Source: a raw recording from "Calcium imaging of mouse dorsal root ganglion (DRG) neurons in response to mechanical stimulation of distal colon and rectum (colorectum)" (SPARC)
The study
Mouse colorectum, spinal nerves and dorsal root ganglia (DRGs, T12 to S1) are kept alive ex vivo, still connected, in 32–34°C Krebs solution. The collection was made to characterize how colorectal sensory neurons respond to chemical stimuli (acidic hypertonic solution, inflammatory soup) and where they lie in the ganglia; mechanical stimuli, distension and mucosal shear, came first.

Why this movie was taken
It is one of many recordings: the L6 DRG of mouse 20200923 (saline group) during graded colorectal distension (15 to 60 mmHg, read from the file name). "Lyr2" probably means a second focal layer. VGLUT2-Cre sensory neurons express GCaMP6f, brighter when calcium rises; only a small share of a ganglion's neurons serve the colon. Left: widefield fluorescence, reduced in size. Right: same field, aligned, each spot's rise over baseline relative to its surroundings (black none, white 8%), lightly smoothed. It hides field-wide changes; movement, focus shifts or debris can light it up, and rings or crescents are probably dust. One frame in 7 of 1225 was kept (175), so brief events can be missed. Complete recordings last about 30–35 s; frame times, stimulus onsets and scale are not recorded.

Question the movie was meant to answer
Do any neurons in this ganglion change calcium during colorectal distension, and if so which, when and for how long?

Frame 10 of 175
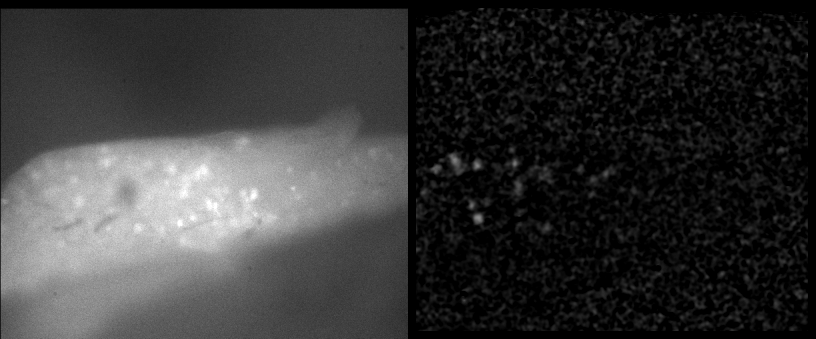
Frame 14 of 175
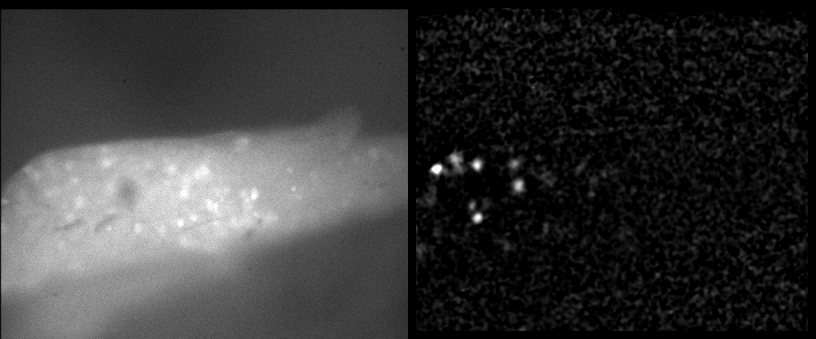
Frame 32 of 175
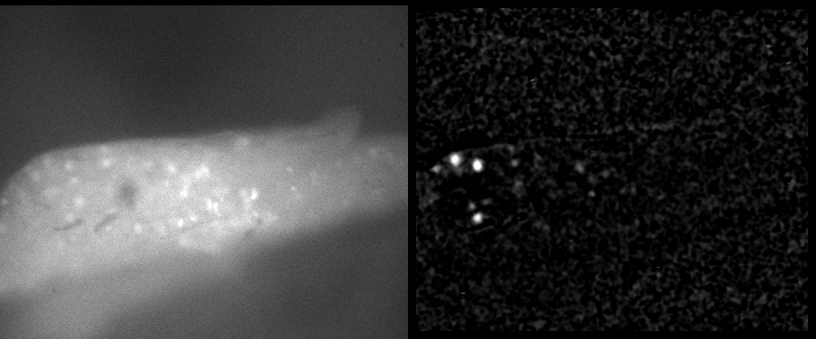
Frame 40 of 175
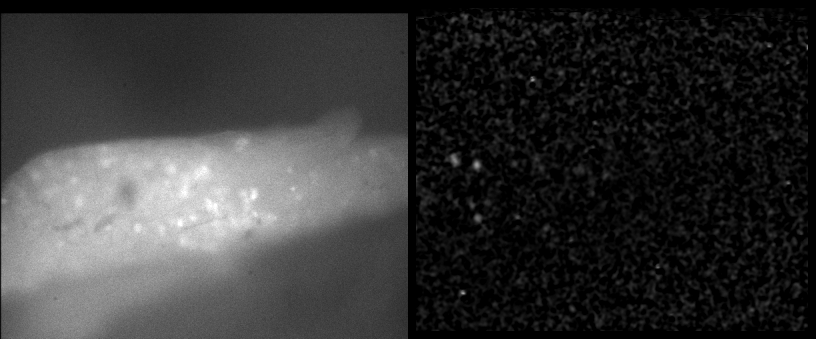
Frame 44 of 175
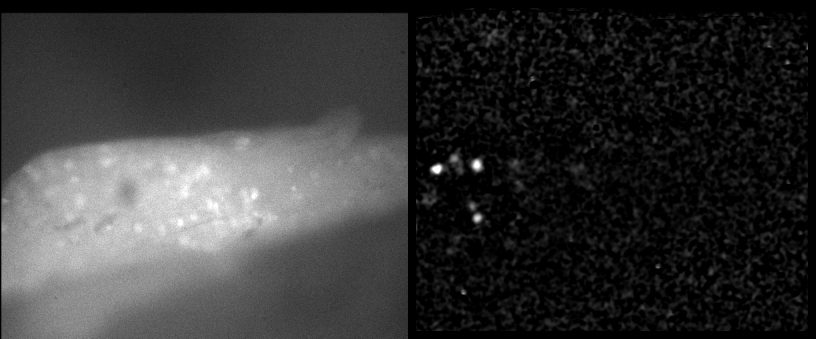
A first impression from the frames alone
The first, presumably gentlest step evokes the broadest response, and later larger pulls evoke less. Seen: about half a dozen somata rise strongly at the first pull, fewer at the second, and mainly the tip cell at the third and fourth, although the pull grows and is largest last. The tip cell's bout also shortens each time. Known: stretch afferents usually fire more as pressure rises. Inference: these afferents may signal stretch onset and desensitise over the 1.5 s pauses, or their endings may be unloaded as the wall stays slack after the first stretch. The name 'Lyr2' suggests an earlier series at another focus. If so, a strong first response here implies recovery between series but not between steps. Defocus at larger pulls probably accounts for part of the loss, and pressure was not recorded.

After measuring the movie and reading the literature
Some gut nerve cells fade as stretches grow
In one mouse's ganglion, 6 of 12 stretch-responsive nerve cells responded most to the first, smallest of four bowel stretches and less than half as much to the largest in at least one of three recordings, but two of the cells seen more than once changed their pattern and two other mice showed the opposite trend.

The attached L6 ganglion was filmed while the colorectum was inflated in four steps. What is missing comes first: pressure and wall strain were not recorded, no equal-pressure or randomised series was available, and each cell's own focus was not measured. So a decline can be seen here but its cause cannot.

The tissue's displacement, preserved in the alignment border, shows four pulls, each larger than the last. The paper's 5-s steps imply about 0.2 s per frame and pauses of about 1.6 s (inference).

In the main movie 4 of 7 responding somata are largest at the first pull and under half that at the last; Lyr1 has 3 of 7 and Lyr3 2 of 5, or 6 of 12 distinct cells in at least one recording. The first pull is not the broadest: the second recruits as many or more cells in all three recordings. The tip cell keeps its amplitude, though its bouts shorten.

Defocus was the obvious threat. In the main movie inactive somata lose a median quarter of their contrast at the last pull, with wide spread, so that movie cannot settle it for each cell. Lyr1 does for three cells: they fall to about half a percent, while the worst inactive soma there keeps 0.56 of its contrast. Lyr3 stays in focus on average, but its worst soma loses 35%, so it helps less. The lower cell declines in 3 of 3 recordings and, in Lyr1, is back at baseline before each later pull, so residual calcium does not explain that instance.

Much speaks against a general rule. Lyr3's average is nearly flat. There the tip cell ignores the first pull and (165,69) is largest at the third, though both answered the first pull in the main movie. Only 2 of 6 re-recorded cells meet the strict criterion every time. In two other mice 0 of 6 L6 somata are largest at the first step and averages grow. T12 was uninformative. Cells were chosen from the rise map, so fractions are not population estimates.

Adaptation during a fast ascending series is the simplest account, at about even odds. Run-down to repeated phasic distension is already known in mouse colonic afferents at 9-minute intervals (PMC4220011), while ramps 15 minutes apart repeat well (PMC10894664). Wall creep or altered colon shape is the main rival and would better explain changing profiles.

I found no mention of shrinking responses in the source passages read. What is left is modest: single-cell, seconds-scale examples in one ganglion, and a caution that ascending steps confound pressure with history.

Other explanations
1. Mechanical: wall creep or slack unloading endings, or changing colon shape or contraction; 25%. For: ganglion does not return to rest (gap offset 4-7 px); tip and (165,69) change profile between trials, which altered local strain would explain. Against: pull increment does not shrink (about 9, 9-10, 12, 22 px), but displacement is only a proxy. Not testable here.
2. Indicator, soma or conduction effects; 12%. For: raised baseline before some pulls (lower cell in main 4.5% before step 2). Against: in Lyr1 the lower cell is back at baseline before steps 2-4 (0.0, -1.3, -1.5%) and still declines; one cell, one recording. Conduction failure is untested.
3. Defocus as main cause; 8%. For: sharpness falls with pull in main and Lyr1. Against: the Lyr1 worst-case argument; Lyr3 median contrast stays 1.03, 0.97, 0.98, 1.01. Caveat: the worst Lyr3 inactive soma falls to 0.65 at step 4, which could account for much of the upper and lower cells' fall in Lyr3, less easily that of (190,111). Focus was not measured for each responder.
4. Sampling, selection, bleaching or misalignment; 5%. Somata were picked from the rise map, not blindly, favouring large, long responses, so fractions are not population estimates. Field brightness falls about 3.5% and is divided out; a +/-2 px search does not restore responses.

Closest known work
PMC4220011 (opened in passages), nearest: mouse colonic splanchnic afferents under repeat phasic distension to 80 mmHg; an initial peak adapts to a plateau, second and third distensions 9 min apart evoke smaller peaks until stable, and such desensitisation is called typical. Same: successive distensions evoke less. Left as new: rising pulls seconds apart, single L6 somata (6 of 12 in one ganglion), and change of profile between trials in 2 of 6 re-recorded cells.
PMC6513768 (opened): same lab and stimulus, GCaMP6f in L6; threshold classes; warns that GCaMP magnitude for the same activity varies across neurons; Figure 3B caption may show such traces.
PMC6288476 (review, passages): pelvic muscular afferents adapt more slowly than splanchnic ones.
PMC13254814 (preprint, passages): bladder type II afferents plateau as pressure rises; occasional fibres are inhibited by noxious stimuli.
PMC10894664 (passages): ramps 15 min apart give repeatable increases.
PMC3791392 (searched for adaptation terms only): nothing relevant returned.

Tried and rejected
Defocus as sole cause: rejected for three Lyr1 somata by the worst-case contrast loss, not individually for main. Misalignment: +/-2 px search does not restore responses, though taking a maximum also raises the baseline. Field-wide bleaching: small. Fixed cell tuning: rejected for tip and (165,69) (main-Lyr3 trace correlation 0.47 and -0.22; upper 0.84, lower 0.79, (185,110) 0.68). A ganglion-wide rule: rejected by Lyr3's flat average and by mice 20200612 and 20200624 (averages 0.5, 3.3, 4.6, 4.3% and 1.7, 2.6, 4.0, 6.2%), where the same kind of measure finds growth. Those used 3 somata each, step windows judged by eye and a smaller ROI; in 20200612 one soma falls from step 3 to 4 (5.9 to 3.2%). A check misread their stacked panels and was discarded. Main somata (163,107), (201,79), (168,172) were left out because contrast loss dominates them; Lyr1 spots (192,166), (229,104), (204,167) and Lyr3 (210,132), dark at baseline (0.82-0.88) and tracking the pull, are treated as vessel or pigment blur. Lyr3 (204,65) was left out as weak.
Processing: traces come from the raw-fluorescence panel, not the rise map. It is reduced, aligned, and one frame in 7 is kept. Single-spike transients last about 1.3 s, so at roughly 0.2 s per frame (inferred) peaks may be underestimated but a several-second response is not lost; this should not depend on step number.

